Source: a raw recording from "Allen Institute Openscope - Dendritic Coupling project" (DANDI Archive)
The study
Awake head-fixed mice, free to run on a wheel, watch Gabor-patch sequences and natural movies to which they were habituated and whose patterns are violated in later sessions. The collection was made to test whether coupling between apical dendrites and cell bodies depends on how well visual input matches predictions.

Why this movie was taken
One recording of many, not chosen for what it shows; it may be uneventful. Male mouse 644972 (Rbp4-Cre;Camk2a-tTA;Ai93, 161 days), posteromedial visual area. Two-photon GCaMP6f in layer 5 pyramidal neurons; brightening reports calcium rises with activity. Two simultaneous planes: left, nominal 24 µm, aimed at apical dendrites; right, nominal 304 µm, aimed at cell bodies. A bright cell can ghost at the same spot in the other panel. Clip 0 to 50.11 s, 160 frames, about 0.32 s each (9.5 Hz, 3 raw frames averaged). Gabor sequences throughout: four 0.3 s images, then 0.3 s blank, every 1.5 s; surprise sequences 7.8–10.5 and 30.4–36.1 s. Recorded mean running speed 0 cm/s throughout. Motion-corrected and denoised by the authors; fixed contrast set separately per panel, gamma 0.7; cropped and shrunk. Averaging blurs single-image responses. Scale not recorded; orientation may be rotated or mirrored.

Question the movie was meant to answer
Does activity in the dendritic and somatic planes vary over time, and does any change relate to regular or surprise sequences or between planes?

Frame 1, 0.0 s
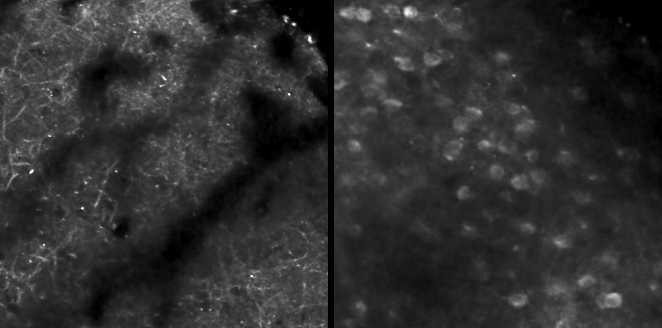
Layer 5 pyramidal neurons are being watched at both ends. Their cell bodies lie in the deeper plane, and their apical dendrites climb to layer 1, where thin tuft branches fill the shallow plane as a mesh of fine processes and bright puncta. Dark, branching bands there are most likely surface blood vessels, which carry no GCaMP6f and can also shade tissue beneath them.

From other work, basal dendrites near the soma receive mainly local and feedforward input, while the tuft receives much feedback from higher areas. Somatic spikes can travel back up the apical trunk, and strong tuft input can trigger dendritic calcium spikes that promote bursting. The experiment asks whether this coupling changes when Gabor sequences break a learned pattern; the first surprise comes at 7.8 s.

For now the mouse is still and viewing regular sequences. Many somata are dim rings around darker nuclei, as expected for an indicator largely kept out of the nucleus, and a few are brighter. One frame cannot separate recent spiking from higher expression or better focus, so this is only a reference. Nor can a given tuft branch be assigned to a particular soma, because the connecting trunks lie between the planes.

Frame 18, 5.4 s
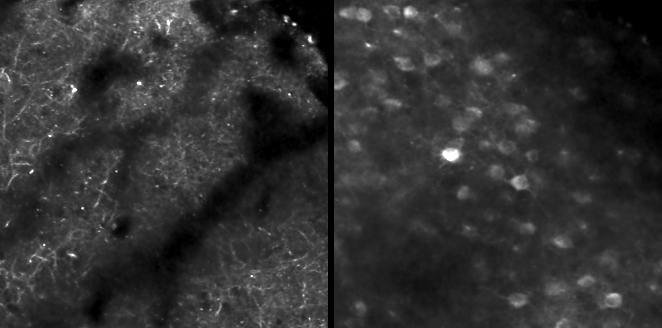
Individual layer 5 neurons are firing at different times rather than the population rising together, all during regular sequences. One soma in the central cluster brightens by 1.9 s, is strongest at 3.5 s and is still above its starting level at 5.4 s. GCaMP6f usually decays within about a second after brief spiking, so this neuron probably fired repeatedly. A second neuron, inconspicuous at 4.4 s, saturates the display by 5.4 s with fine proximal dendrites visible around it, probably a strong burst. It overlaps a dim, ring-shaped neighbour that seems unchanged.

In layer 1, short tuft segments and puncta light up at scattered sites and mostly fade by the next view; several are bright at 5.4 s. They have no bright counterpart at the same positions in the somatic plane, so ghosting is unlikely. Backpropagating spikes or local dendritic events could both explain them. This variability before any surprise is the baseline later changes must exceed.

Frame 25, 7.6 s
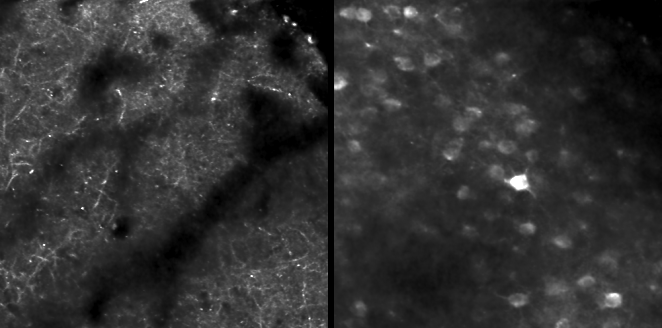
Activity moves among a few layer 5 neurons, one of them firing repeatedly, still without a population-wide rise. The neuron that was saturated at 5.4 s stays so at 5.7 s, then fades to a small crescent beside its dim neighbour by 6.3 to 6.9 s. That roughly one-second decline fits GCaMP6f unbinding and calcium clearance after firing stopped.

The central-cluster soma that peaked at 3.5 s fires again, with proximal dendrites visible: it is bright at 6.3 to 6.6 s, less than half as bright at 6.9 s, then saturated by 7.6 s, so it probably fired in two strong bouts. A soma at the field edge flashes at 6.3 and 7.6 s, and a third peaks weakly at 5.7 to 6.0 s.

In layer 1, a long branch beside a vessel and separate segments elsewhere follow the central soma: they rise at 6.3 to 6.6 s, fall by 6.9 s and climb higher by 7.6 s. Two matched bouts make one cell plausible, with the tuft invaded by backpropagating spikes or firing dendritic spikes, though the trunk is unseen and the field-edge soma shares some of this timing. The soma's weaker peak at 3.5 s brought no clear rise in the long branch. Because these changes began before 7.8 s, they cannot be surprise responses.

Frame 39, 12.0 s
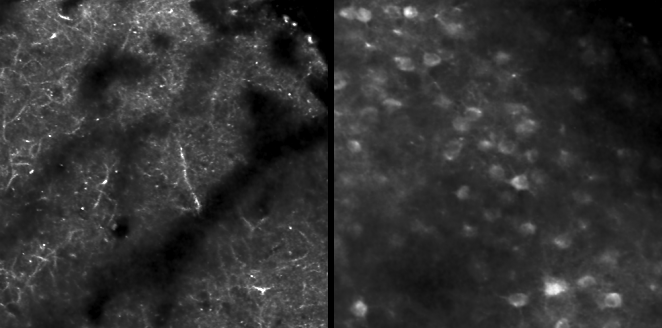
The first surprise (7.8 to 10.5 s) recruits no population-wide rise; individual layer 5 neurons keep firing in turn. The neuron already saturated at 7.6 s stays so at 8.2 s, dims by 9.1 s, then rebounds at 9.5 to 9.8 s and again at 10.7 s, so its separate bouts began before the surprise and outlast it. Its matching layer 1 segments fade from about 8.5 s and follow the later bouts only weakly. Other somata brighten briefly at 8.5 to 8.8 s and 9.5 s.

At 10.4 s, near the surprise's end, a group of branched tuft segments saturates, then mostly fades by 11.0 s. A soma beneath that region brightens at the same time, partly recovers and fires again at 11.7 s without a second tuft rise. The branching shape argues against ghosting, so this may be one neuron whose tuft joins only some of its bursts. In a related study only the fourth image of a surprise sequence was altered (PMC10860604), which would put one near 10.2 s, so a response is possible. Several other somata brighten together at 10.7 s, about when regular sequences resume.

By 12.0 s another soma fires strongly, and within the same third of a second a long tuft branch and a short branched segment light up elsewhere. Backpropagating or dendritic calcium spikes could explain these branch-wide rises. One surprise cannot separate any of this from spontaneous variation.

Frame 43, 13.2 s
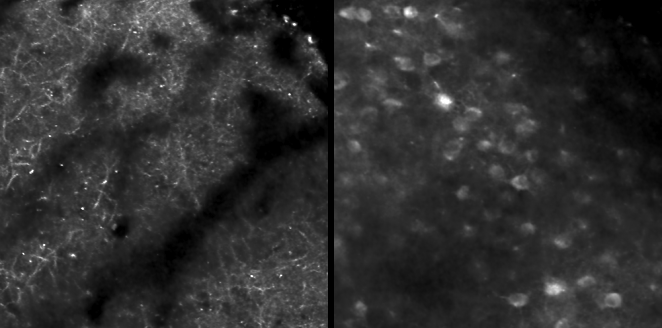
With regular sequences back, activity still passes between individual layer 5 neurons. The strongly firing soma peaks at 12.3 s and fades gradually through 13.2 s. A neuron in another cluster, faint at 12.6 s, rises at 12.9 s and saturates by 13.2 s. A short process pointing at its soma brightens with it, probably a proximal dendrite filling with calcium during a burst.

In layer 1, the long tuft branch and the short branched segment rose with the first soma, stay bright at 12.3 s, then drop sharply by 12.6 s, faster than that soma fades. Thin dendrites often clear calcium quickly because of their high surface-to-volume ratio, and slower somatic decay is known from V1 layer 5 cells (PMC6974354), although continued somatic firing could also explain the difference. Another tuft group lights up at 12.6 to 12.9 s and dims by 13.2 s as the new soma reaches its brightest, so that soma is an unlikely parent. A soma cut off by the field edge brightens weakly with the group, as it did when the same segments lit up at 2.2 s, which makes it the better candidate. About two seconds after the surprise ended, this activity resembles the earlier baseline.

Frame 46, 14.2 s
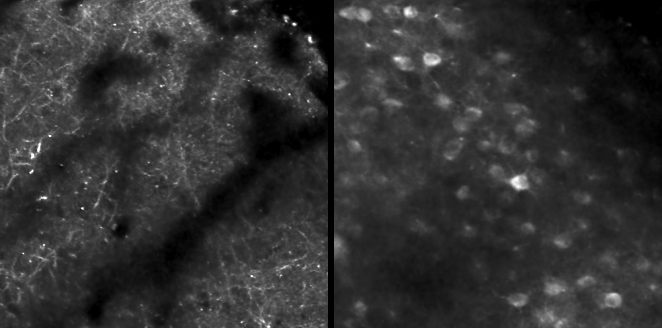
Activity returns to a repeatedly firing layer 5 neuron and reaches a new one as the previous cell falls silent. The soma saturated at 13.2 s drops steeply by 13.9 s and is only modestly bright at 14.2 s, and its neighbouring process fades with it, consistent with calcium clearance after a burst. The soma with several proximal dendrites that fired through the surprise had returned to baseline by 13.2 s; it is rising at 13.9 s and brighter at 14.2 s, though weaker than before. A ring-shaped soma in another cluster rises mainly at 14.2 s, its nucleus still darker than its cytoplasm.

In layer 1, the small tuft group that lit up at 2.2 and 12.6 s rises again at 13.9 s and strengthens by 14.2 s. The soma cut off by the field edge follows the same course, so a third match supports one cell, although its trunk is unseen. The long branch that followed the repeatedly firing soma rises only slightly. By the 1.5 s cycle, a regular sequence should start near 13.8 s. An image response is therefore possible, but one cycle cannot exclude spontaneous firing.

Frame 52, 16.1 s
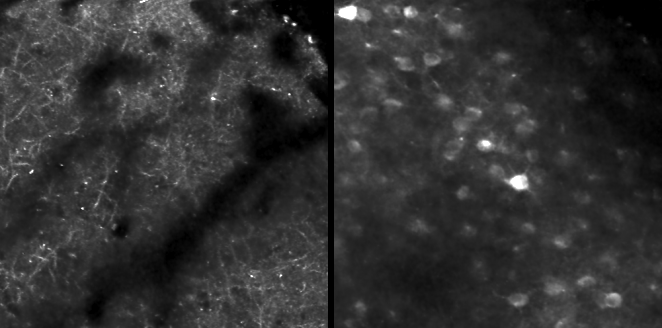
Layer 5 firing keeps moving between neurons, and the repeatedly active cell fires once more. The soma with several proximal dendrites dims from 14.2 to about 14.8 s and stays low until 15.8 s, then saturates by 16.1 s with its dendrites visible. Its calcium had largely cleared before this stronger burst. The ring-shaped soma also fades, while another soma peaks at 15.1 s. A soma at the field edge rises at 15.4 s and saturates by 15.8 s. A small neuron in the central cluster brightens strongly at 16.1 s.

In layer 1, the earlier tuft group drops sharply by 14.5 s, as the cropped edge soma fades more slowly. Another short branch lights up through 14.8 s and is much weaker by 15.1 s. The tufts then stay quiet as the field-edge soma saturates, though its own tuft may lie outside this view. At 16.1 s the branch beside a vessel and separate segments that rose with the repeating neuron at 6.6 and 7.6 s brighten with it again. Its weaker burst at 14.2 s barely moved them, so the tuft may join only when the soma fires strongly.

This neuron's two rises fall at different points in the estimated 1.5 s cycle, which weakens the suggestion of a fixed image response.

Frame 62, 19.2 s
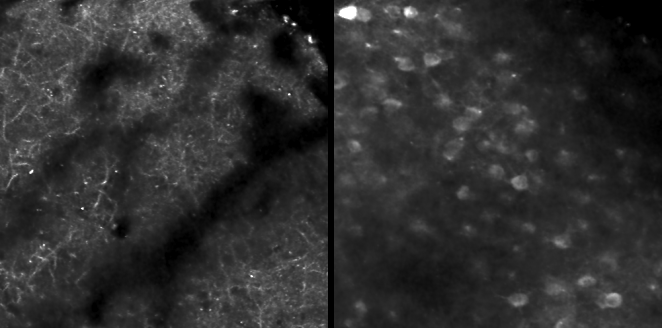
The repeating layer 5 neuron fires again, strengthening the case that its soma and part of the tuft act together. Its calcium drops by 16.7 s, saturates again at 17.0 s, then declines through 18.3 s. In layer 1, the same segments follow a similar course: bright at 16.1 s, weaker at 16.7 s, brighter along a longer branch beside a vessel at 17.0 s, and largely gone by 17.6 s. The same segments matched this soma's bouts at 6.6 and 7.6 s, so one cell is likely, with backpropagating spikes or dendritic spikes as possible causes, though the trunk is unseen and other tuft segments also light up.

The soma with the short process, last seen firing at 13.2 s, saturates again at 16.7 s and fades over about 1.5 s, while a separate blurred neuron brightens more weakly. A different tuft branch brightens at 18.0 to 18.3 s before another soma rises at 18.6 s, so that pair is not clearly linked. By 19.2 s most cells in both planes are quieter, but the field-edge soma has fired again at 18.6 to 18.9 s and is still saturated. All this occurs during regular sequences, so strong tuft activity does not require surprise.

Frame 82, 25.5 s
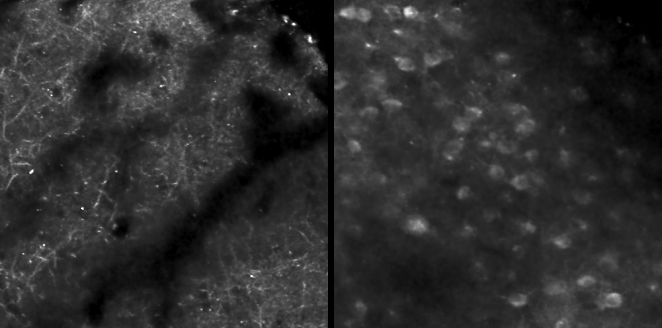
Layer 5 enters a sparser spell during regular sequences, with single neurons firing against a mostly steady background. The field-edge soma stays saturated from 19.2 to 20.2 s; its calcium falls by 21.4 s, leaving its paired neighbour little changed. Another neuron, barely visible before, rises from 21.7 s, peaks at 22.7 s and is nearly back to baseline by 24.6 s. The blurred neuron in sparser tissue that fired at 16.7 s is bright again at 25.5 s. Both lack a dark nucleus, so they probably lie partly above or below the focal plane and show up only when active.

In layer 1, the short tuft segment that lit up at 18.3 s brightens again at 21.4 s, drops by 22.1 s and flickers more weakly at 22.4 s, with no soma rising alongside the first flash. A local dendritic event is possible, but in V1 almost every tuft transient has a somatic counterpart (PMC6974354), so a parent soma outside the imaged plane is likelier. At 24.9 s a few other segments flash briefly with two faint somata. Activity can thus thin out without any change in sequence type, which widens the baseline before the 30.4 s surprise.

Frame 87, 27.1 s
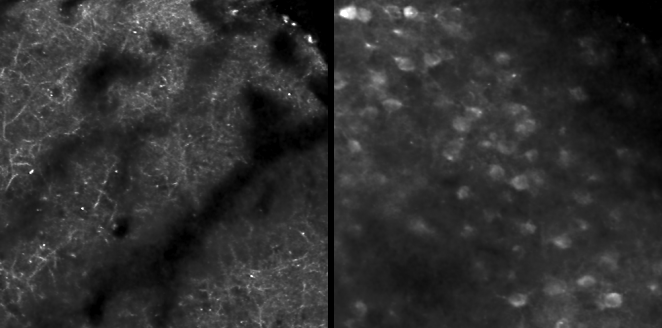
Layer 5 activity hands over from one neuron to another, and the sparse spell of regular sequences continues. The blurred soma that was bright at 25.5 s dims steadily through 26.2 s and is almost back in the background by 27.1 s, a smooth decline expected as calcium clears and GCaMP6f unbinds after firing stops. As it fades, one member of the paired somata at the field edge jumps to saturation by 26.2 s, holds through 26.8 s and begins to dim by 27.1 s, while its partner changes little. This is probably the edge neuron that was active at 19.2 to 20.2 s, now in a second burst. Another soma brightens modestly by 27.1 s.

The edge neuron's rise falls soon after a sequence onset estimated near 25.9 s, but one alignment cannot establish a visual response.

Layer 1 stays quiet apart from a few small puncta; no branch-wide tuft rise accompanies the edge burst. That could mean weak tuft invasion, or simply a tuft outside this view.

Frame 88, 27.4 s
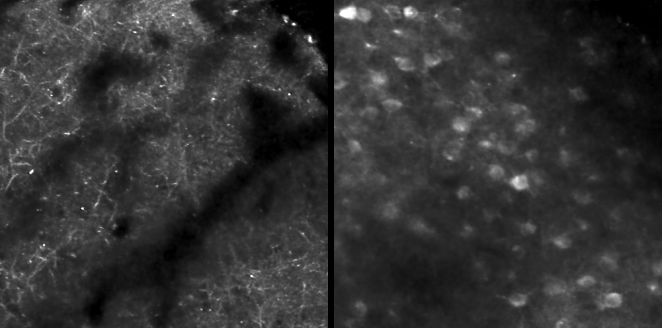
Layer 5 and layer 1 brighten together within a third of a second, a shallow rise spread across both planes that interrupts the sparse spell. More than four fifths of the cell bodies gain a little signal and the surrounding neuropil brightens too, without any shift of the tissue, so shared input or many weakly active processes are likelier than one cell's burst. Fewer than one in eight somata rise clearly above this level.

The strongest is the repeatedly firing soma at the border of the central cluster, which was still at baseline at 27.1 s. A rounder soma in that cluster and a small neighbour rise more weakly, a blurred cell, probably out of focus, emerges in the sparser tissue, and the soma already brightening at 27.1 s climbs further. The edge neuron also brightens again, suggesting renewed firing.

In layer 1, one of the segments that matched the border soma's earlier bursts brightens moderately and its long branch beside a vessel only slightly. The rise coincides with an estimated sequence onset near 27.4 s, perhaps too early for a visual response. A change in arousal, shared input or chance could also explain it, but the surprise is still three seconds away.

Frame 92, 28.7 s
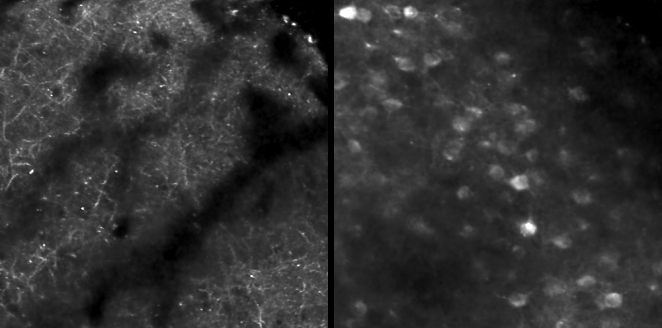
The broad shared rise in both planes peaks at 27.7 s and subsides, and firing passes to a different layer 5 neuron. The soma at the cluster border, its rounder neighbour and the blurred cell all peak at 27.7 s and drop by 28.0 s. The blurred cell then sinks into the background, while the border soma stays moderately bright, probably through residual calcium or some continued spiking. The rise began in the sample nearest the estimated sequence onset, so a visual response is possible, but other onsets brought nothing comparable.

Another neuron rises faintly at 28.4 s, then saturates by 28.7 s with a thin proximal dendrite visible, probably a fast burst late in the estimated sequence.

In layer 1, a beaded tuft branch beside a vessel lights up at 27.7 s and is mostly gone by 28.0 s. Two of the segments that followed the border soma at 16.1 and 17.0 s also brighten, more weakly than then, whereas a third stays dark; the beaded branch had not joined those earlier bursts and so may belong to another cell. A different branch brightens at 28.4 s as the new soma first rises, but is weaker by 28.7 s when that soma saturates, so the burst's peak did not drive it. All this precedes the second surprise.

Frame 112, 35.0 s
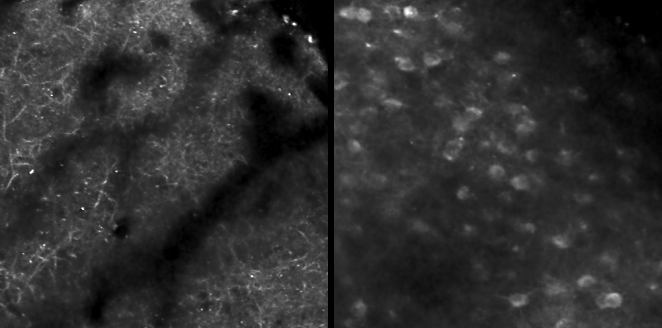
Layer 5 becomes quieter during the second surprise, with no population-wide rise in either plane. Just before it, the soma saturated at 28.7 s clears most of its calcium by 29.6 s, the border soma fires again at 29.0 s, and two others burst at 29.3 s: one further out, and the neuron overlapping the dim ring in the central cluster, last seen firing at 5.4 s.

The usually steady partner in the edge pair jumps at 30.6 s and saturates by 30.9 s, so the two neurons can fire independently. A blurred, probably out-of-focus neuron in the sparser tissue rises from 30.9 s, peaks at 31.2 s and fades by 32.8 s. Both rises begin just after the 30.4 s onset. If only the fourth image of a surprise sequence is altered, as in a related study (PMC10860604), they come before the first altered image near 31.3 s, so surprise would not explain them. A second blurred cell flashes at 32.1 s. From about 33 to 35.0 s nearly every soma stays near baseline.

In layer 1, the border soma's segments stay dark through its 29.0 s burst. At 32.1 s the tuft group seen at 14.2 s brightens weakly, again with the soma cut off by the field edge; no stronger branch-wide rise occurs. Suppression by surprise is possible, but similar quiet occurred during regular sequences.

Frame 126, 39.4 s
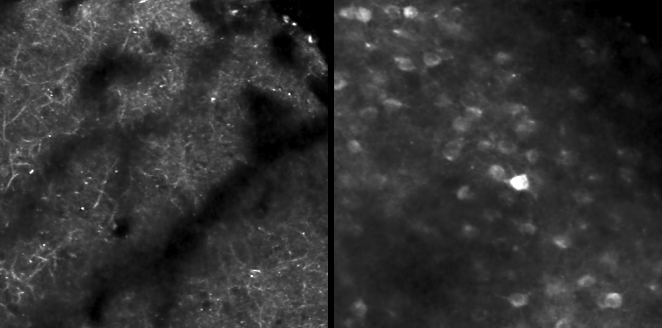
Layer 5 stays mostly quiet for about three seconds after the surprise ends at 36.1 s, until one neuron fires strongly. Because the quiet outlasts the surprise, it gives little support to suppression specific to it. The main exception is a soma at the field edge that jumps at 36.6 s, peaks at 36.9 s and fades by 37.8 s, probably a brief burst. It was still at baseline at 36.2 s, so it fired after regular sequences resumed. This is the soma that brightened beneath the branched tuft segments at 10.4 s, yet those segments stay dark now. If they belong to it, its tuft does not join every burst. A few other somata rise moderately between 37.5 and 38.1 s.

The repeatedly firing soma at the central cluster's border rises slightly by 38.8 s, then saturates by 39.4 s with thin proximal dendrites visible, suggesting that weak firing grew into a burst. That steep rise falls late in the estimated regular sequence or its blank, while its round neighbour changes much less.

In layer 1, the segments that followed this soma at 16.1 and 17.0 s brighten with it at 39.4 s, again supporting one cell. A separate short segment is brightest at 39.1 s and weaker at 39.4 s, so the strongest somatic firing cannot explain its onset.

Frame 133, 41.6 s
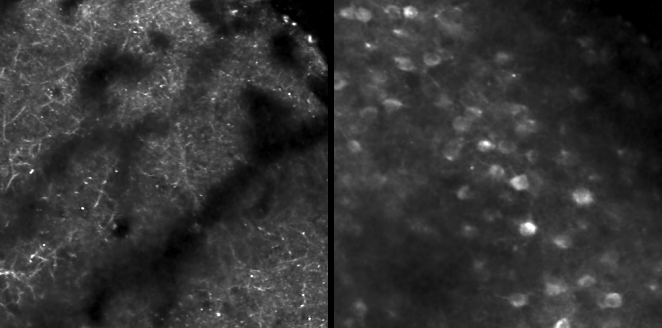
The quiet spell in layer 5 gives way to overlapping bursts in several neurons, about four to five seconds after the surprise and during regular sequences. The neuron saturated at 39.4 s holds to 39.7 s, dims by 40.0 s and then levels off above its earlier brightness, suggesting lingering calcium or continued low-rate spiking.

Between 40.3 and 41.0 s, a central-cluster soma and another at the field edge, with a proximal dendrite visible, both saturate; both decline by 41.6 s. Another soma rises modestly at 40.3 s, falls back by 41.0 s, then climbs strongly by 41.6 s as a blurred neighbour joins it. Those two rises probably fall at different points in the 1.5 s cycle, arguing against one fixed image response. The paired bursts fall near an estimated onset at 40.9 s, but shared input and chance remain possible.

In layer 1, a beaded process near the field edge lights up by 40.3 s and persists, so its onset precedes the paired saturation. A separate branch brightens by 41.6 s, but neither has a clear somatic partner.

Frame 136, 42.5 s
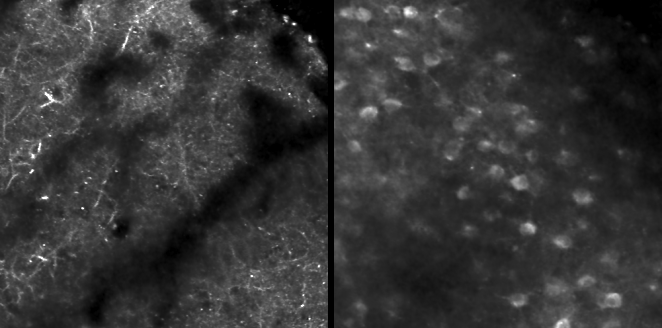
Several layer 5 neurons and many tuft branches raise their calcium together, the widest layer 1 event so far. A ring-shaped soma near the field edge, dim through 42.2 s, brightens sharply by 42.5 s with its nucleus still darker. Within the same third of a second, layer 1 segments light up, including a branched one almost above that soma and two long processes further away. The processes' shapes differ from the soma's ring, so ghosting is unlikely.

More than one cell probably takes part. Among the active segments is the group that lit up at 2.2, 12.6 and 14.2 s, and the soma cut off by the field edge brightens with it again, as on those occasions. The branched segment may belong to the ring-shaped soma, but this is their first clear match. Shared input to several cells is therefore likelier than one spreading tuft. This sampling cannot show which end led.

The earlier bursts are ending: the saturated soma dims steadily, as do the small central-cluster soma and the blurred neuron, consistent with calcium clearance. The tuft process bright at 41.6 s is mostly gone by 41.9 s.

The new event falls near an estimated onset around 42.4 s, so a visual response is possible but unproven. It occurs six seconds after the surprise, again showing that strong tuft activity does not require one.

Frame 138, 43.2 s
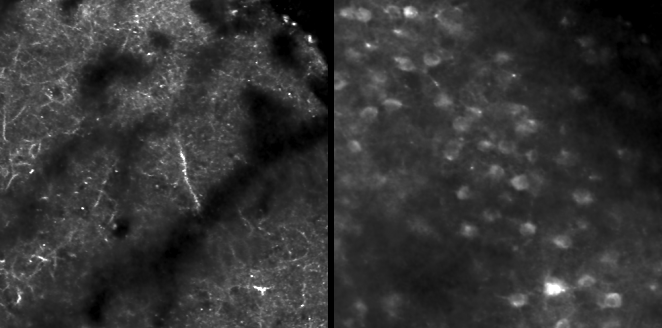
A second layer 5 neuron now fires strongly with its own tuft branches active in layer 1, repeating a pairing seen at 12.0 s, while the previous event subsides. The blurred soma in the lower group rises slightly by 42.9 s, then saturates by 43.2 s with proximal dendrites visible, so sparse firing probably accelerated into a burst. In layer 1, a long branch ending beside the large vessel and a short branched segment across it flare only at 43.2 s. This same soma and these same two branches lit up together at 12.0 s and stayed quiet between, apart from a small somatic rise at 41.6 s. Neither branch lies over the soma, so ghosting is unlikely, and the exact repeat is strong evidence for one neuron although the trunk is unseen. Because the weak somatic rise is seen first, backpropagating spikes that triggered tuft calcium entry are plausible.

The ring-shaped soma still glows at 42.9 s and is dim by 43.2 s, whereas the branched segment that rose with it has dropped by 42.9 s, fitting faster clearance in thin dendrites. Other segments from that event last longer, and one brightens further at 42.9 s with a weak soma near the lower field edge, as expected if several cells took part. The new burst falls mid-sequence by the estimated cycle, while the previous one came near onset, so the two share no single timing.

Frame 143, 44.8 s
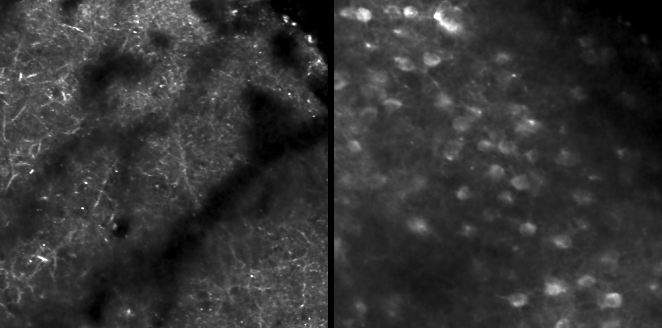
Firing passes rapidly through several layer 5 neurons as the lower-group burst ends. That soma is still saturated at 43.5 s, when the long layer 1 branch and the branched segment are already dimming. The tuft is near baseline by 43.8 s, while the soma fades through 44.8 s. This again fits faster clearance in thin dendrites, although later spikes may have invaded the tuft less well.

A soma in the upper cluster brightens only at 43.5 s, another at the central cluster's border peaks at 43.8 s, and a blurred neuron in sparser tissue rises from 43.5 s to about 44.1 s, then fades. Layer 1 shows no branch-wide partner for them. A field-edge soma then saturates at 44.4 s and falls as a second one saturates at 44.8 s, when several short tuft segments light up. Their coincidence allows coupling, but the segments are scattered and could belong to several cells.

The estimated onset is near 43.9 s, yet some rises precede it and others follow, so no shared image response is evident.

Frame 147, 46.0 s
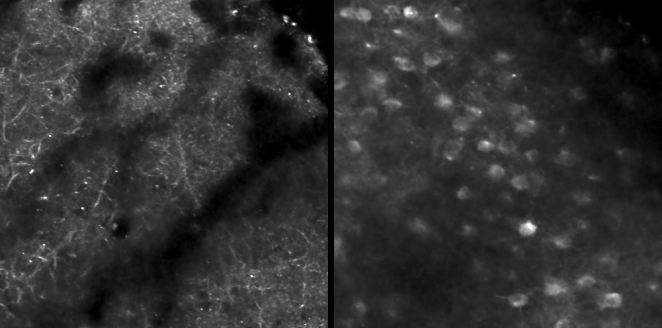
Layer 5 firing spreads through a rapid relay of neurons while layer 1 quiets, apart from one familiar tuft group. Two well-separated somata brighten together by 45.1 s, peak at 45.4 s and dim by 45.7 s, so shared input is possible. A central-cluster soma then jumps to near saturation at 45.4 s, holds at 45.7 s and falls by 46.0 s. A more isolated soma beyond the cluster rises slightly at 45.7 s and saturates by 46.0 s, suggesting firing that built into a burst. A shallow brightening across many cells peaks near 45.1 s and then fades, so the relay rides on a modest shared rise.

The field-edge soma bright at 44.8 s holds to 45.1 s, then fades as its calcium clears. The short tuft segments that lit up with it are brightest at 45.1 s and much weaker by 45.4 s, a shorter signal than in the soma. At 45.7 to 46.0 s the tuft group last bright at 42.5 s rises again, and the soma cut off by the field edge rises slightly with it, as before. No new branch matches the four new bursts, so their tufts were weakly invaded or lie outside this view.

The pair's rise precedes the estimated onset near 45.4 s, probably falling in the blank, while the last burst comes mid-sequence, again arguing against one common image response.

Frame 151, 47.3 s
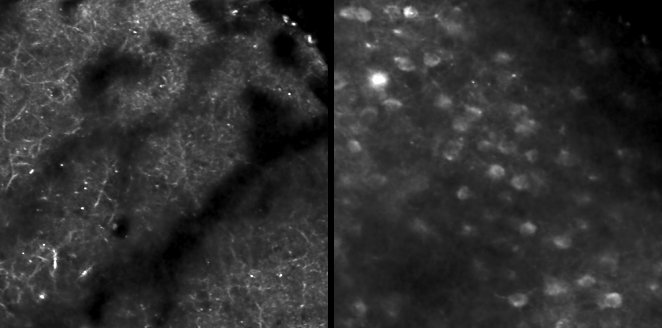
Firing passes to another layer 5 neuron as two others fall silent. The isolated soma stays bright at 46.3 s, then loses calcium through 47.3 s; a central-cluster soma peaks weakly at 46.3 s and fades alongside it. A blurred soma in the upper group, one of the pair that fired at 45.4 s, is barely raised at 46.6 s, saturates by 47.0 s and stays so at 47.3 s, which fits a stronger burst. The estimated onset near 46.9 s allows a visual response, but doesn't establish one.

In layer 1, the long branch beside the large vessel keeps only a faint, steady glow to 46.3 s, left from its 43.2 s event, and does not rise with the isolated soma. Short tuft segments elsewhere rise faintly at 47.0 s and strongly only at 47.3 s, after the new soma saturated. The same segments lit up together at 3.2 s while this soma was silent, and they stayed dark when it fired at 22.7 and 45.4 s. They therefore more likely belong to another cell, whose soma is unseen, than to a late invasion of this neuron's tuft. A central soma also brightens modestly at 47.3 s.

